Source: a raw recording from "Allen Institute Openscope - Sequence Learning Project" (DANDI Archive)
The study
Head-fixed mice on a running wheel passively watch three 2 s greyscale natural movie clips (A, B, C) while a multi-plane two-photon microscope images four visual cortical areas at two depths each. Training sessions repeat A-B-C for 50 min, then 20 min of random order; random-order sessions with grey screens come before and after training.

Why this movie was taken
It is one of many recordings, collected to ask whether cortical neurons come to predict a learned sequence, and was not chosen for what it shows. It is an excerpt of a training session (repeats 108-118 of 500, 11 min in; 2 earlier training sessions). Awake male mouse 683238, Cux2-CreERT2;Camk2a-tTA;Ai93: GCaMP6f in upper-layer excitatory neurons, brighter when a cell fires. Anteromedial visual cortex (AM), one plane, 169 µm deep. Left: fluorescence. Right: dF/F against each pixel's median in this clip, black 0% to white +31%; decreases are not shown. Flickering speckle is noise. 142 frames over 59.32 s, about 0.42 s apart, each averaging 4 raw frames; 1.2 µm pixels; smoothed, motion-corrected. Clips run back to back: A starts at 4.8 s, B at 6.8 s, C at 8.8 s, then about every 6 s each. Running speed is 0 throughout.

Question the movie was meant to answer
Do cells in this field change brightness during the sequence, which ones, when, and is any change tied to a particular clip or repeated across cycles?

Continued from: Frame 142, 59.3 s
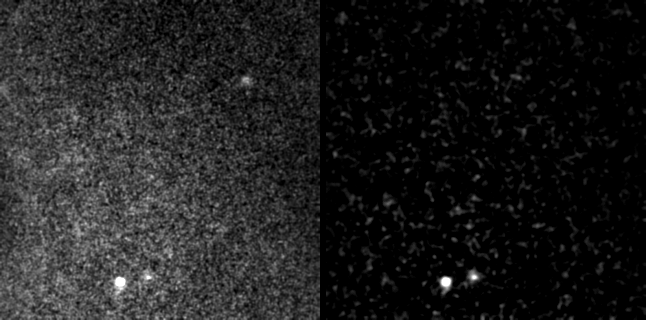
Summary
Layer 2/3 excitatory cells in AM receive visual and other cortical input. Spikes admit calcium, which brightens GCaMP6f until it is cleared. Activity was sparse and arose without running. Most cells changed membership between cycles, but two kept a fixed place in the sequence.

An upper-left soma fired midway through B at 1.7, 7.6, 13.5, 25.7, 31.6, 37.9, 43.3, 49.6 and 55.5 s, with a near-noise rise at 19.8 s, each time fading within about 1 s. A soma below and left of the upper bright cell fired late in A at 6.3, 12.2, 18.1, 24.0, 30.3, 36.2, 48.4 and 54.3 s. Small, changing groups often joined it, most broadly at 12.2 s, but group and cell alike were absent at 41.7-42.5 s. C was usually sparse, though several cells fired at 45.0-47.1 s and 52.2-53.0 s.

Both bright resting spots proved to be responsive cells. The upper one burst late in B at 20.2 and 26.1 s and in A at 23.1-23.6 s, with no strong burst afterwards. The lower one burst at 55.1 and 56.8 s, then recovered slowly while a separate cell to its right fired. Background followed the clips: up in B, at the start of C and briefly at A's onset.

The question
Yes for two cells, not clearly for the rest. The upper-left soma responded 0.5-1.3 s into B, clearly in nine of ten Bs. The late-A soma responded 1.0-1.7 s into A in eight of nine complete As, missing only the A at 40.9 s. Across the field, these two alone repeated at one phase more consistently than expected when cycles were shifted at random against each other. In primary visual cortex, layer 2/3 cells likewise fire in brief episodes fixed in movie time but variable in strength (PMC8397750). Cells rising late in C could anticipate A, but different cells did so in different cycles. Silence is weak evidence: in this genotype single spikes were detected only about 40% of the time even at high resolution (PMC8060029). Because order was fixed, image content, sequence position and prediction cannot be separated.

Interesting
1. The two locked cells mark neighbouring phases, late A and then mid B, but their gain varies, and the late-A cell fell silent in the very cycle when its usual companions did. A shared drop in arousal or excitability could do this, or chance. The locking is fairly sure, the shared gain is not. Trace both cells through all 500 repeats alongside pupil size, then compare A and B in random order: a content response should follow its clip whatever came before.

2. The two cells brightest at rest stayed bright for about 2 s or more after strong bursts. Cells dimmer at rest that also fired strongly, such as the leading late-A cells, halved in roughly 1 s, and the mid-B cell faded within about 1 s. Repeated spiking, larger calcium loads or strong indicator buffering could explain this. The slow decay is fairly sure, its cause is not, and display saturation hides its start. Fit unsaturated traces, check nuclear filling and record spikes electrically.

3. The background is probably stray monitor light rather than neuropil. It changed by nearly the same amount in dim and bright tissue and followed nearly the same course on every repeat of each clip. A similar course appeared in a random-order recording of this mouse and in V1 of another mouse. It lifts dF/F everywhere and can make cells seem to vanish when it falls. Confidence is fairly high, though a small neuropil part cannot be excluded. Play the clips with the laser off.

